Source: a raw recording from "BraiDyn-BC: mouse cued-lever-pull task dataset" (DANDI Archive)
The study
Water-restricted, head-fixed mice learned over 15 sessions to pull a lever with the right forelimb after a tone for water. The collection, 25 mice, was made to relate cortex-wide activity to movement and learning; mice were also imaged at rest and, under anaesthesia, during sensory stimulation.

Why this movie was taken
It is an awake resting recording after training day 15, with the animal satiated: no tones or rewards, lever free to pull. Male VGluT1-Cre::Ai162 mouse, 129 days old, GCaMP6s in excitatory neurons, wide-field through intact skull (population signal, not single cells). Olfactory bulbs top, visual cortex bottom, left hemisphere left. Left panel: blue-excited fluorescence, fixed contrast. Right panel: blue minus violet dF/F (reduces blood-flow signals; some remain on vessels), relative to each pixel's 25th percentile in this clip, -4.0% black to +19.2% white; brighter = more active. 199 frames, 0-59.4 s, about 0.3 s apart, each averaging 9 raw frames, so faster events are blurred; excerpt of a longer recording, not chosen for content. Scale not recorded. Lever pulls (s): 0.2-0.6, 4.1-4.7, 7.5-8.0, 8.5, 8.8, 16.9-17.1, 24.4-26.1, 26.8, 32.8-33.1, 33.4, 34.9-36.0, 36.3-36.6, 37.7-39.2, 47.3-47.5, 57.5-58.1. No licks detected.

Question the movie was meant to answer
How does activity across the dorsal cortex vary in space and time at rest, and does it relate to spontaneous lever pulls and body movement?

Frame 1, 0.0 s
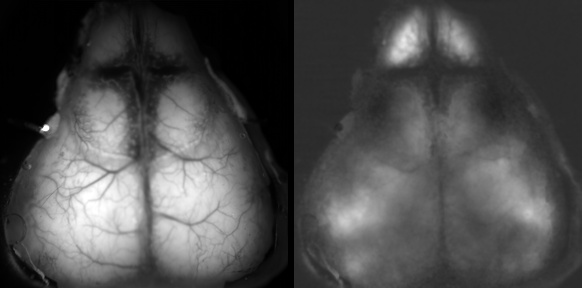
The dorsal cortex and olfactory bulbs are seen here through intact skull, with GCaMP6s reporting calcium in VGluT1-lineage excitatory neurons: cortical pyramidal cells and, in the bulbs, mainly mitral and tufted cells. Spiking and synaptic drive let calcium enter these cells, and each pixel pools many cell bodies and much neuropil. GCaMP6s decays over hundreds of milliseconds or more, so the signal trails the spiking. Thalamic input, connections between areas, callosal fibres linking the hemispheres and arousal-related neuromodulators together shape this activity. With no tones or rewards and the animal satiated, the recording asks how much of the activity follows self-generated movement and how much is internal.

The cortex is already active, and unevenly so. Both bulbs are strongly raised, perhaps through sniffing or ambient odour, though breathing is not measured here. Lateral parietal cortex is raised on both sides, roughly over the barrel fields, and a weaker band reaches toward the limb and trunk areas. This near-symmetry suggests shared drive, probably whisking or body movement, rather than input from one limb. Medial frontal cortex is modestly raised, while lateral frontal and most medial posterior cortex stay low. A pull starts at 0.2 s, within this frame's averaging window, so the slow indicator probably reflects mostly what preceded it.

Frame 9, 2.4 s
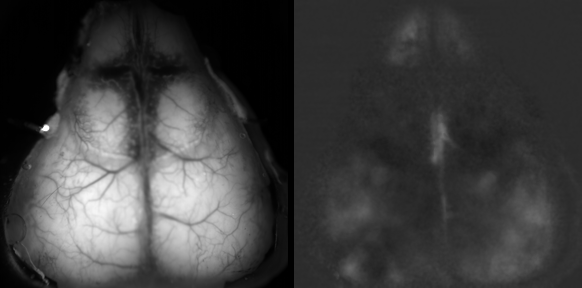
The cortex passes through a brief bilateral activation around the first lever pull and then quiets. By 0.3 s pyramidal populations in both parietal cortices are more active, and from the barrel fields the raised zone fills in toward the limb and trunk areas, holding until about 0.9 s. The hemispheres match even though only the right forelimb pulls, and the load sensor puts body movement over the first 2 s at 1.7 times the session average, so whole-body movement, perhaps with whisking or arousal, probably drives this more than a limb command. Medial frontal cortex fades first, by about 1.2 s. Somatosensory cortex then drops steeply, leaving weak lateral and posterior patches by 2.4 s; spiking probably fell somewhat earlier, since GCaMP6s decays slowly.

The bulbs weaken on an uneven course, dipping at 1.5 s, partly recovering at 2.1 s and falling again, perhaps with changes in sniffing.

The midline streak and its side branch, first seen at 0.6 s and steady from about 1.2 s, follow the sagittal sinus and a draining vein, so they are probably residual blood-volume or flow signal rather than neuronal firing.

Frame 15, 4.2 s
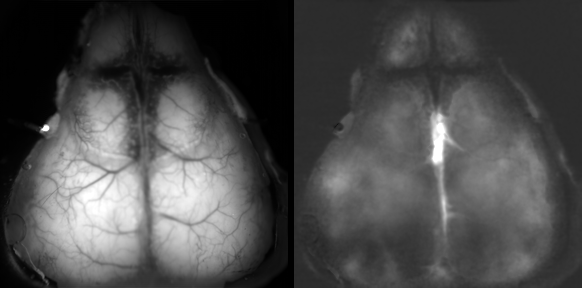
Excitatory populations in the limb and trunk somatosensory areas fall bilaterally into a trough by 3.3 s, nearly 4% below baseline on the left and about 2% on the right, then rebound into a widespread rise around the next pull at 4.1 s. Meanwhile lateral and posterior cortex stay modestly raised and frontal patches strengthen weakly on both sides from 3.0 s, so this is regional rather than global quieting. The load sensor drops to 0.7 of its session average over 2-4 s, so the mouse probably moved less, reducing sensory and thalamic drive; frontal preparation is possible, but one event cannot show it. Delayed blood flow could deepen the trough, though recovery within about 0.6 s favours a neuronal change. The bulbs dip at 3.3 s and recover by 4.2 s, perhaps with altered sniffing.

Recovery is under way at 3.6 s, before the pull; by 4.2 s both hemispheres are raised, with a focus in left lateral parietal cortex. The sinus jumps abruptly, its uncorrected fluorescence rising by over 20%. The imaged brain hardly shifts sideways, far too little to produce this, so blood leaving the sinus is likelier; in other mice, locomotion onset briefly lowers haemoglobin in large draining veins (PMC11931294).

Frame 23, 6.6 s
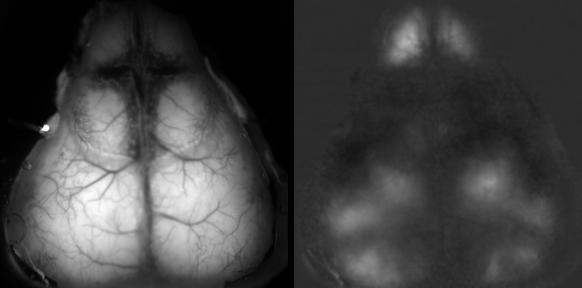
The cortex moves from a broad, movement-associated activation into a restricted set of active areas. During the pull (4.1-4.7 s), excitatory populations in limb and trunk somatosensory cortex strengthen on both sides, with a weaker frontal rise, while body movement over 4-6 s reaches 2.3 times the session average. By 5.1 s the right medial focus is strongest, and a band on each side runs out toward posterior barrel cortex. The right hemisphere is ipsilateral to the pulling limb, so sensory feedback from that limb alone cannot explain this; posture, other limbs or whisking probably contribute.

Frontal activity fades from 5.4 s, and by 6.3 s the anterolateral sensory territory falls below its baseline, while medial limb/trunk and posterior barrel patches persist. The left posterior patch, probably lateral visual cortex, strengthens meanwhile. The right limb/trunk focus still holds about half its peak almost 2 s after release. Continuing local drive probably adds to slow GCaMP6s decay, but about half of this late signal comes from the blood-flow correction, so the persistence is smaller than it looks. The bulbs rise from 5.1 s and stay high, perhaps with renewed sniffing.

The sinus signal reverses by 5.1 s and then fades, fitting venous blood returning.

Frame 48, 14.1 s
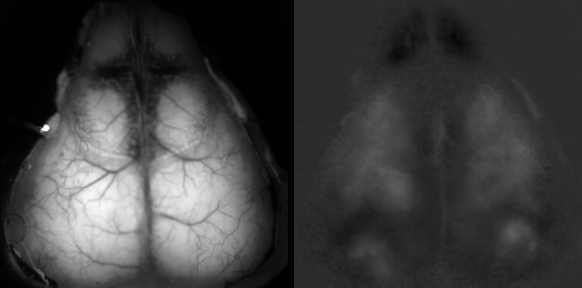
Excitatory populations move from a pull-associated sensory pattern to a lateral frontal one that begins as body movement stops. Around the 7.5-8.8 s pulls, limb and trunk somatosensory cortex is strongly active on both sides. From about 8.1 s activity reaches into the posterior barrel fields, mainly on the left, suggesting that whisking or posture accompanies the pulls. By 10.2 s only the left posterior barrel patch remains prominent, so the bilateral coupling loosens as the response ends.

Lateral frontal cortex then rises on both sides, reaching about 4% at 10.8 s while sensory cortex just behind it dips, and stays near 3% until 14.1 s. Anterolateral sensory cortex joins on the right from 11.7 s and on the left about a second later. Body movement falls to about a third of its session average from 10 s and no pull comes, so internal network drive or small facial movements are likelier than lever use. By 14.1 s the posterior barrel territory is at or slightly below baseline, while lateral visual patches are raised on both sides, the right more.

The bulbs dip at 7.5 s, are strong at 9.0-10.2 s and fall below baseline by 14.1 s, so they do not simply follow lever use; changed sniffing is possible. The sinus signal returns at 7.5 s, again fitting a venous blood change.

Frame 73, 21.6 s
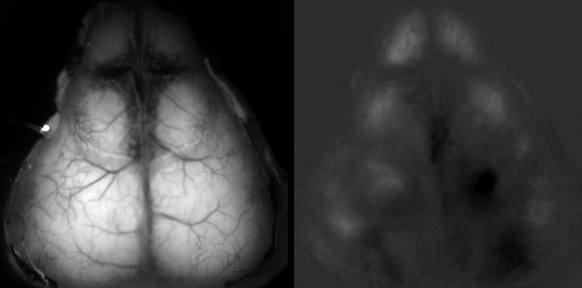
Excitatory populations pass activity from visual to lateral frontal and anterolateral to limb cortex, then fall quiet across most of the dorsal surface. Visual cortex activates from 14.7 s, left first, and peaks on both sides by 15.0-15.3 s, while medial frontal cortex dips. With no programmed stimulus and little body movement (0.4 of average), an eye movement, arousal or internal drive could cause it.

By 16.5 s lateral visual cortex lies at least 4% below baseline, a trough reaching forward toward the posterior barrel fields; local inhibition or delayed blood flow could contribute. A band over lateral frontal and anterolateral cortex, probably orofacial and forelimb sensorimotor, peaks at 15.9 s, a second before the 16.9 s pull, fitting preparation or facial movement. Limb, trunk and barrel cortex rise after pull onset, peak near 17.4 s and with the bulbs stay raised at 18.0 s, as body movement averages 1.7.

Most cortex is suppressed by 18.6-19.2 s as movement falls to 0.4, though lateral frontal patches return at 18.9 and 21.0 s. By 21.6 s the bulbs have recovered, but right limb/trunk cortex keeps a focal low, present since about 20 s, while its left counterpart is slightly raised. Uncorrected fluorescence falls little there, so a local blood change probably contributes to this asymmetry.

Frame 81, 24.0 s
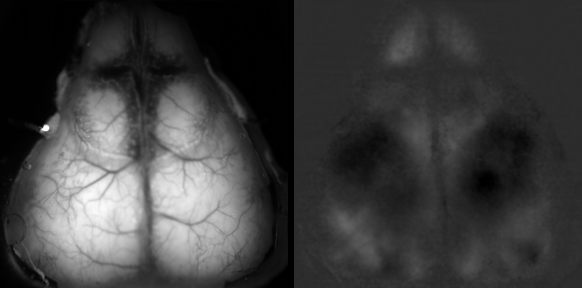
Excitatory populations pass through a broad activation and then a sensorimotor trough, all without a lever pull. By 22.5 s the bulbs are strongly active, along with limb and barrel cortex on the left and posterolateral cortex on the right, perhaps through sniffing, whisking or arousal; body movement over 22-24 s is close to its session average, up from 0.4. Right limb/trunk cortex stays low relative to its surroundings even at this peak, suggesting a local loss of drive, inhibition or uncorrected blood flow.

Frontal and anterolateral cortex falls first, by 23.1 s, while right visual cortex, low at 21.6 s, is strongly active. By 23.7 s the trough covers somatosensory cortex on both sides and the bulbs are below baseline, yet posterolateral visual areas remain raised, so this is not global silencing. Uncorrected calcium fluorescence falls in both limb areas too, so the drop is not just an effect of subtracting blood flow.

By 24.0 s the bulbs and medial frontal cortex are recovering while lateral sensory cortex remains low. With the next pull at 24.4 s, this resembles the trough and rebound before the 4.1 s pull; preparation is possible, but two cases cannot establish it.

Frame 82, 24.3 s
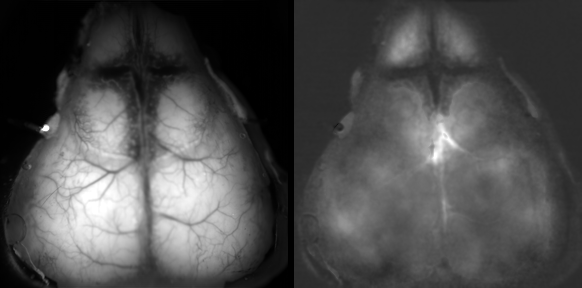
Excitatory populations across both hemispheres leave the sensorimotor trough within a single 0.3 s step, as the 24.4 s pull begins inside this frame's averaging window. Medial frontal cortex, already recovering at 24.0 s, climbs highest in the cortex, to about 9%. Limb and anterolateral cortex, below baseline one frame earlier, is now raised by about 3-6% on both sides, and the left posterior barrel patch by more. The bulbs climb further. The frontal lead fits early recruitment of motor areas, although this cortex borders the sinus. Such a broad, bilateral rise, with body movement over 24-26 s at 2.7 times the session average, fits arousal or whole-body movement recruiting cortex better than a command to one forelimb, and sniffing may add to the bulb signal. Right limb/trunk cortex still lags its surroundings where the trough was deepest, so its local low has not fully reversed.

The sinus and its draining veins also jump sharply, as at 4.2 s. The brain hardly shifts sideways, too little to produce this, so venous blood probably leaves as movement starts. Uncorrected fluorescence in limb cortex also contains a component shared with the violet reference, so the correction matters for the size of the rise more than for its regional pattern.

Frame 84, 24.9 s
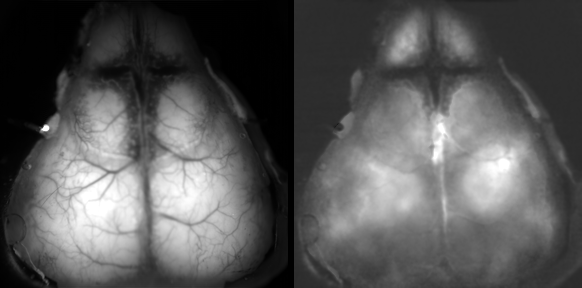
Excitatory populations in limb and trunk somatosensory cortex now ramp up strongly on both sides during the sustained pull. By 24.6 s the right medial territory, the low spot at 24.3 s, is a distinct active domain. By 24.9 s it is the strongest cortical focus, so its earlier lag was brief and reversible rather than a lasting loss of local drive. The left response is broader, joining limb and trunk cortex to the posterior barrel fields. As in the earlier pulls, strong activity ipsilateral to the pulling limb fits feedback from posture, bracing or other limbs, probably with callosal or arousal-related drive.

Frontal cortex rises more modestly, while medial visual cortex stays low and the bulbs remain high with little change, so the gain is regional. The sinus peaks at 24.6 s and its right draining vein fades by 24.9 s, while somatosensory signal keeps climbing. That divergence favours neuronal activity, although the small right anterolateral hotspot lies beside a vessel and may be partly vascular.

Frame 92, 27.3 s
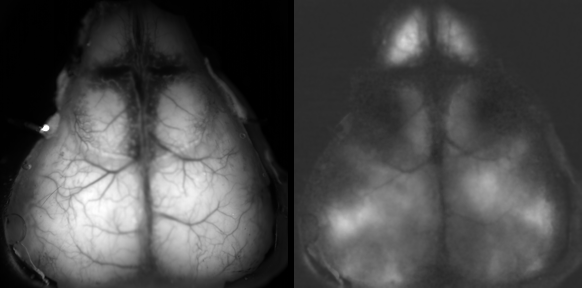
Excitatory populations sustain the limb and trunk response for the rest of the long pull, then contract into the sequence seen after the 4.1 s pull. Activity spreads into the posterior barrel fields, where the left patch is among the strongest foci by 25.8 s, and medial frontal cortex, active since pull onset, strengthens further, suggesting whisking or posture joins the lever movement. Somatosensory cortex and the bulbs peak near 26.4 s, just after release. Body movement stays at 1.5 times the session average over 26-28 s, so continuing movement probably sustains them, along with slow GCaMP6s kinetics.

Anterolateral cortex weakens from about 26.4 s and lateral frontal cortex reaches its baseline by 27.3 s. By then limb and trunk activity has dropped sharply, leaving a right medial focus and both posterior barrel patches. The 26.8 s pull brings no new rise, so lever movement alone does not set the response; bout context or arousal probably matters.

The sinus signal falls by 25.8 s while cortex stays high, which supports a neuronal plateau. Uncorrected calcium fluorescence falls steeply with the corrected signal after 26.4 s, so the drop is largely neuronal too.

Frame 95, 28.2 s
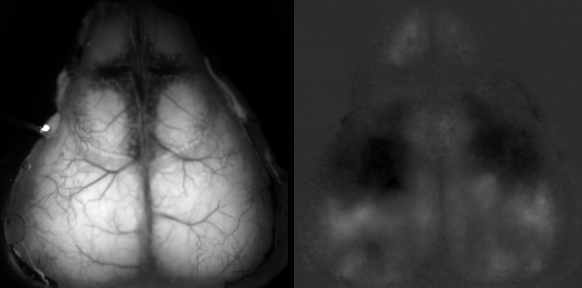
Excitatory populations in sensorimotor cortex fall into a bilateral trough as the pull bout ends, while posterior areas hold on. A low appears over lateral frontal and left anterolateral cortex at 27.6 s, then deepens step by step and spreads backward and medially. By 28.2 s it lies about 2% below baseline over probable forelimb and orofacial cortex on both sides, reaching the limb territory on the left. Body movement falls from 1.5 to 0.4 of its session average, so sensory feedback and arousal drive probably drop. Baseline here is each area's own lower quarter rather than a resting level, so GCaMP6s simply decaying toward quiet could also cross it; more inhibition is possible but not required. Delayed blood flow contributes little on the left, where uncorrected fluorescence falls as much.

The right medial focus shrinks gradually and is faint by 28.2 s, while both posterior barrel patches dim but persist, perhaps with continued whisking. Medial frontal cortex subsides too. Both bulbs fall together, probably as sniffing or arousal changes.

This resembles the sequence after the 4.1 s pull, but here the trough also takes in left limb cortex.

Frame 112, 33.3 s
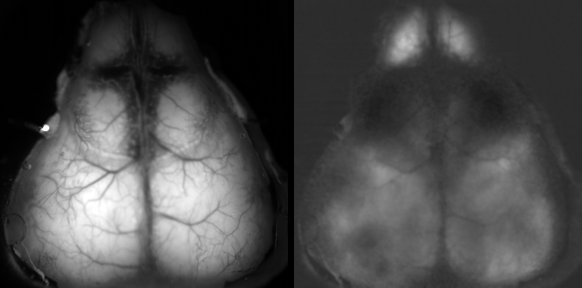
Excitatory populations reverse their front-to-back balance twice, first without any pull. The sensorimotor trough starts to fill frontally by 29.1 s, lingering in limb cortex until about 30 s, and by 30.6 s lateral frontal and anterolateral cortex is active on both sides while medial posterior cortex dips. By 31.2 s posterolateral visual areas are at their lowest on both sides, at least 4% below baseline, and the left recovers before the right, perhaps through inhibition or reduced thalamic drive. As around 14.1 s, this frontal phase coincides with bulbs below baseline and with a nearly still body (0.4-0.5 of average), which hints at a quieter sniffing state. Unrecorded facial movement remains possible.

The bulbs and lateral barrel cortex are active by 32.4 s, before the 32.8 s pull, fitting sniffing, whisking or rising arousal; body movement over 32-34 s averages 1.8. By 33.3 s limb, barrel and visual cortex are broadly raised, while lateral frontal cortex is below baseline, so pulling does not require a net lateral frontal rise. Apart from a weak flicker at 33.0 s, the sinus and veins stay darker than the surrounding cortex, unlike at 24.3 s, which favours neuronal activation.

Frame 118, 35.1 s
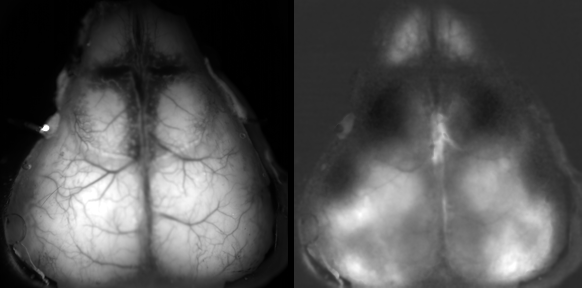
Excitatory populations reorganise from a broad rise into sharply separated domains, mostly between pulls. After the brief 33.4 s pull, limb and trunk cortex strengthens on both sides by 33.9 s, and activity on the left extends into the posterior barrel field, the strongest focus there by 34.5 s. Posterolateral visual areas then climb bilaterally, the right most extensively, while medial visual cortex stays moderate. Body movement stays at 1.6-1.8 times its session average across 32-36 s, so the lever-free gap is not a rest; this back-and-outward order fits continuing body movement, perhaps with whisking, then visual or arousal-related drive.

Meanwhile lateral frontal cortex sinks further below baseline, and by 35.1 s left anterolateral sensory cortex, probably orofacial or anterior barrel, has weakened to a local low close to its baseline. Inhibition or reduced drive is plausible. A low front beside active posterior cortex looked like a bout-end state after earlier pulls, but here it builds before one. The 34.9 s onset at first adds only about 1% in limb cortex.

The bulbs peak near 34.5 s, then drop, perhaps with altered sniffing. The sinus swings from low to high within 0.6 s, probably through a change in venous blood.

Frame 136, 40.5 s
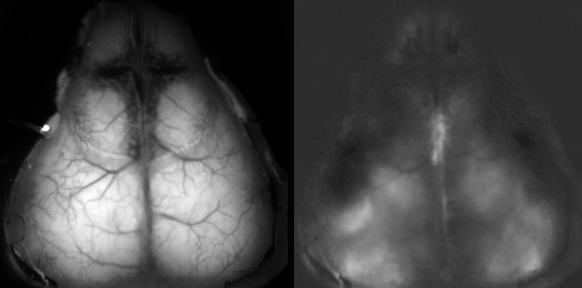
Excitatory populations in limb, trunk and barrel cortex stay strongly active through the pull bout, then collapse together after it ends. By 35.7-36.0 s limb and trunk activity has strengthened on both sides, so the 34.9 s onset was followed by a delayed main rise. Posterolateral visual areas meanwhile fade until about 37.5 s, then climb steeply to 38.7 s during another pull, which suggests a separate drive such as eye movement or arousal.

Near the 37.7 s onset, medial frontal cortex rises bilaterally and the lateral frontal trough fills, fitting motor recruitment. Posterior barrel fields reach a plateau by 38.7 s, probably with whisking, and body movement over 38-40 s is the highest of the recording so far, 3.2 times the session average. Lateral frontal cortex is back at its baseline by 39.6 s, after release, while sensory cortex remains high.

By 40.5 s limb cortex and the bulbs have dropped steeply and anterolateral cortex, especially left, lies below baseline; left barrel and posterolateral visual patches persist. Movement falls to 0.5 of average after 40 s, so reduced feedback and arousal probably explain this. The sinus stays high through the fall while uncorrected limb fluorescence drops, favouring a neuronal component.

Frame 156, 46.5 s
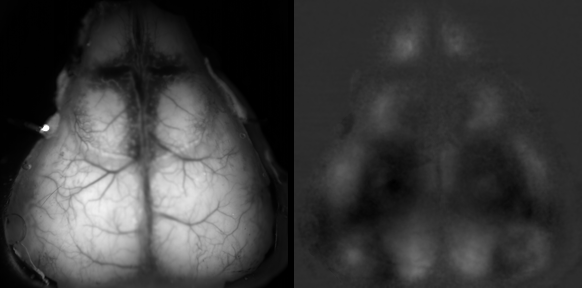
Excitatory populations move from the fading post-pull pattern into a frontal then visual sequence, and finally a somatosensory trough, all without a pull and with body movement at 0.4-0.5 of its average until 46 s. Posterior barrel and visual patches fade by 41.4 s, while limb and trunk activity declines more slowly. Frontal and anterolateral cortex rises modestly on both sides from about 42.3 s, and at 43.8-44.4 s the bulbs lie below baseline after a brief rise, again pairing this frontal phase with a quieter sniffing state.

Visual cortex then activates, the right lateral part leading from 44.1 s, and fills bilaterally by 45.6-45.9 s with a sharp anterior border. As at 15.3 s, an eye movement, arousal or internal drive could cause it; gross body movement is unlikely.

By 46.5 s limb, trunk and posterior barrel cortex lies below baseline, about 3% in left and 1% in right limb cortex, while medial visual, lateral frontal and far-lateral sensory cortex stays raised and the bulbs recover. This regional selectivity favours reduced thalamic drive or local inhibition over global silencing, though delayed blood flow may contribute. The sinus signal fades over seconds, fitting blood-volume recovery.

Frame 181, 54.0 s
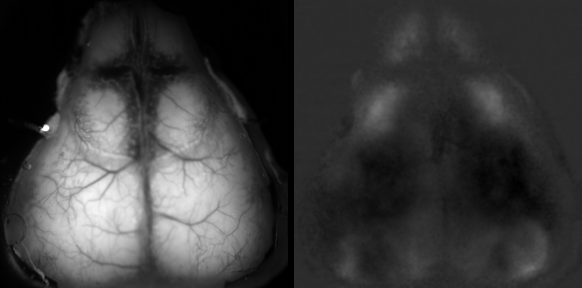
Excitatory populations in limb and trunk somatosensory cortex rebound from their trough around the brief 47.3 s pull and stay active for about 5 s, then give way to a lateral frontal state. At 47.7 s both limb/trunk areas, the barrel fields and especially the bulbs are raised, fitting body movement with whisking and sniffing. The barrel response soon narrows to a left posterior band, and the bulbs fall below baseline by 51.6 s, yet paired limb/trunk foci persist to 52.8 s and strengthen again at 49.2 and 52.2 s without a pull. GCaMP6s decay cannot produce such renewed rises. Body movement averages 0.9 over 48-50 s but only 0.3 over 50-52 s, so static posture or recurrent drive is likelier than continuing gross movement. The dark sinus and vein follow a separate course, probably from blood volume.

By 54.0 s limb, trunk and barrel cortex is 2-3% below baseline, while lateral frontal cortex, probably orofacial or premotor, has been active on both sides since 53.4 s. The next pull is 3.5 s away and no licks are detected, so facial movement or internal drive is likelier than immediate preparation. The bulbs are below baseline as this phase begins and weakly raised at 54.0 s, so the link between frontal phases and quiet sniffing is only partial.

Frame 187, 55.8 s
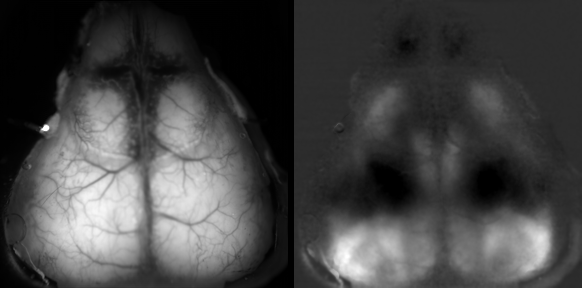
Excitatory populations in visual cortex fire two brief bursts while limb and trunk cortex stays suppressed, with no pull until 57.5 s and body movement at only 0.3 of its session average. The first burst appears by 54.6 s, strongest on the right. The lateral visual areas fall below baseline by 55.5 s while medial visual cortex stays modestly raised, and both hemispheres then surge at 55.8 s, the left posterolaterally most, to about 15%. With the body nearly still, an eye movement, arousal or internal drive could cause this. The 0.3 s swing in both directions suggests discrete volleys followed by inhibition, rather than sustained input.

A strip beside the midline, probably retrosplenial, cingulate or medial motor cortex, rises with each burst, first mainly on the right and then on both sides. In other mice retrosplenial and cingulate/secondary motor cortex respond to visual stimuli together with visual areas (PMC4458613). The bulbs and, more weakly, lateral frontal cortex run opposite, dipping during bursts and recovering at 55.5 s, so sniffing-related and visual-medial states may alternate.

A slight image shift at 55.8 s changes the skull edge, but it is far too small to make the surge, which stops sharply at the suppressed limb cortex.

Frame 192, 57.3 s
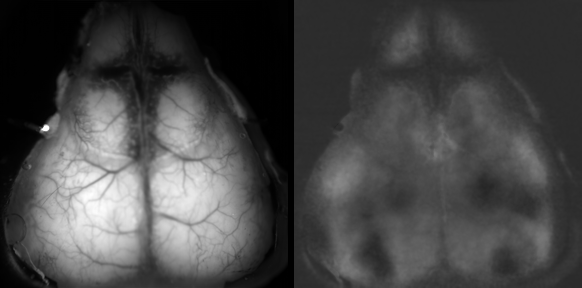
Excitatory populations in visual cortex complete a third burst, then yield as somatosensory cortex and the bulbs recover around the next pull. Visual activity wanes by 56.4 s, returns on both sides at 56.7-57.0 s and drops at 57.3 s. A focal low in each posterolateral visual area, already visible within the fading second burst, remains there, perhaps from local inhibition. The strip beside the midline fades and returns with visual cortex, supporting their coupling. The bulbs again dip as visual cortex surges and rise strongly as it falls, supporting alternation with a sniffing-related state. Lateral frontal cortex instead weakens along with visual cortex by 56.4 s, so its earlier opposition was not consistent.

Limb and trunk cortex begins recovering by 56.7 s, before the 57.5 s pull, left ahead of right. By 57.3 s, whose averaging window includes pull onset, lateral barrel cortex is active bilaterally, fitting whisking, preparation or arousal. The midline vessels brighten in this last frame, as at earlier movement onsets, and venous blood probably leaves them; the gradual recovery before it is unaffected.

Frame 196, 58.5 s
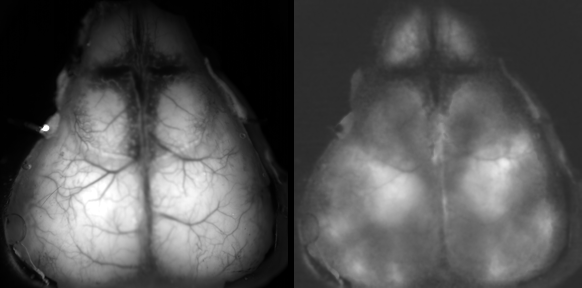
Excitatory populations in limb and trunk somatosensory cortex switch from suppression to strong bilateral activity across the 57.5-58.1 s pull. The rise starts in lateral barrel and anterolateral sensory cortex. By 57.9 s it spreads medially and backward into the former trough, and by 58.5 s the paired limb/trunk domains are the strongest cortical foci. This order fits whisking or forelimb movement followed by trunk and hindlimb adjustment. Body movement averages 1.5 over 58-60 s, so continued climbing after release could reflect ongoing feedback as well as slow GCaMP6s kinetics. Frontal cortex rises modestly by 57.6-57.9 s, then eases while sensory cortex grows, fitting brief motor recruitment.

The posterolateral visual lows fill, right before left, so that suppression was temporary. The bulbs drop near baseline at 57.9 s without a visual burst, then strengthen as posterior visual patches rise, so the suggested alternation was too general.

The sinus surges at 57.6 s and drops sharply by 58.2 s, probably as venous blood leaves and returns, while somatosensory signal keeps climbing, which favours neuronal activation.

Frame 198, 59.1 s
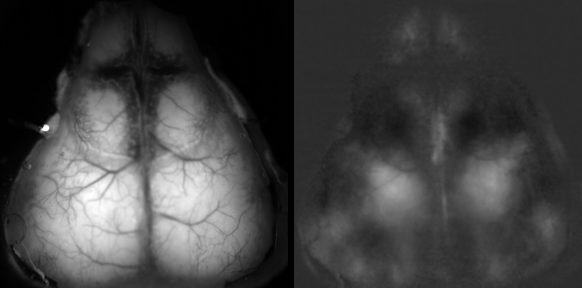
Excitatory populations in limb and trunk somatosensory cortex stay active on both sides about 1 s after release, while most of the cortex around them falls back. Both domains dim by about a third and narrow, whereas lateral frontal cortex returns nearly to baseline by 58.8 s and slips below it bilaterally by 59.1 s. Anterolateral sensory cortex, similarly active on the right at 58.5 s, fades faster than the limb/trunk core despite carrying the same indicator. Body movement averages 1.5 over 58-60 s, so continuing posture or hindlimb feedback, or recurrent drive, probably adds to slow GCaMP6s decay. Much of the remaining limb/trunk excess now comes from the blood-flow correction, since the uncorrected fluorescence has fallen to about 3%, so its persistence is probably overstated.

This frontal-low, limb-high pattern also followed the 37.7-39.2 s pull, fitting withdrawal of motor drive or inhibition once a pull ends. Posterior visual patches weaken, and a far-lateral patch on the right stays clear. The bulbs hold until 58.8 s and then fall steeply, perhaps as sniffing changes.

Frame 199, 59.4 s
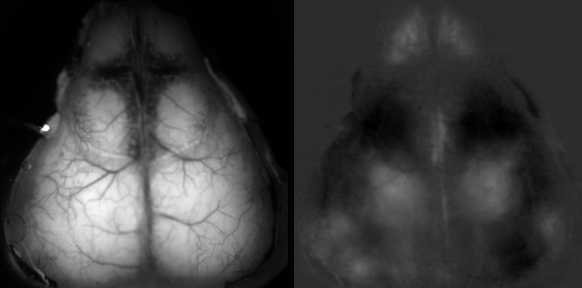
Excitatory populations in lateral frontal and anterolateral sensory cortex sink further below baseline on both sides about 1.3 s after release, and the paired limb/trunk domains now fade as well. Those domains stay above baseline after blood-flow correction but dim at similar rates in the two hemispheres, as falling limb and postural feedback plus slow GCaMP6s decay would produce; their uncorrected fluorescence is already back at its low range, so how much firing remains is uncertain. The frontal low, about 3% and present before correction too, probably reflects withdrawn drive or inhibition, although decay toward quiet can also cross a baseline set at each area's lower quarter.

Posterior cortex splits between the hemispheres: a focal low opens in right posterolateral visual cortex, where one sat before the pull, while a small left posterior patch holds steady. Local input or inhibition therefore probably differs between the sides.

The bulbs recover slightly, by 1-2%, staying below their 58.8 s level, perhaps with sniffing; one frame cannot show whether the decline has ended. The skull edges darken a little, by under 1%, so a small shared offset may add to the cortical drop, but it cannot explain the contrast between regions.

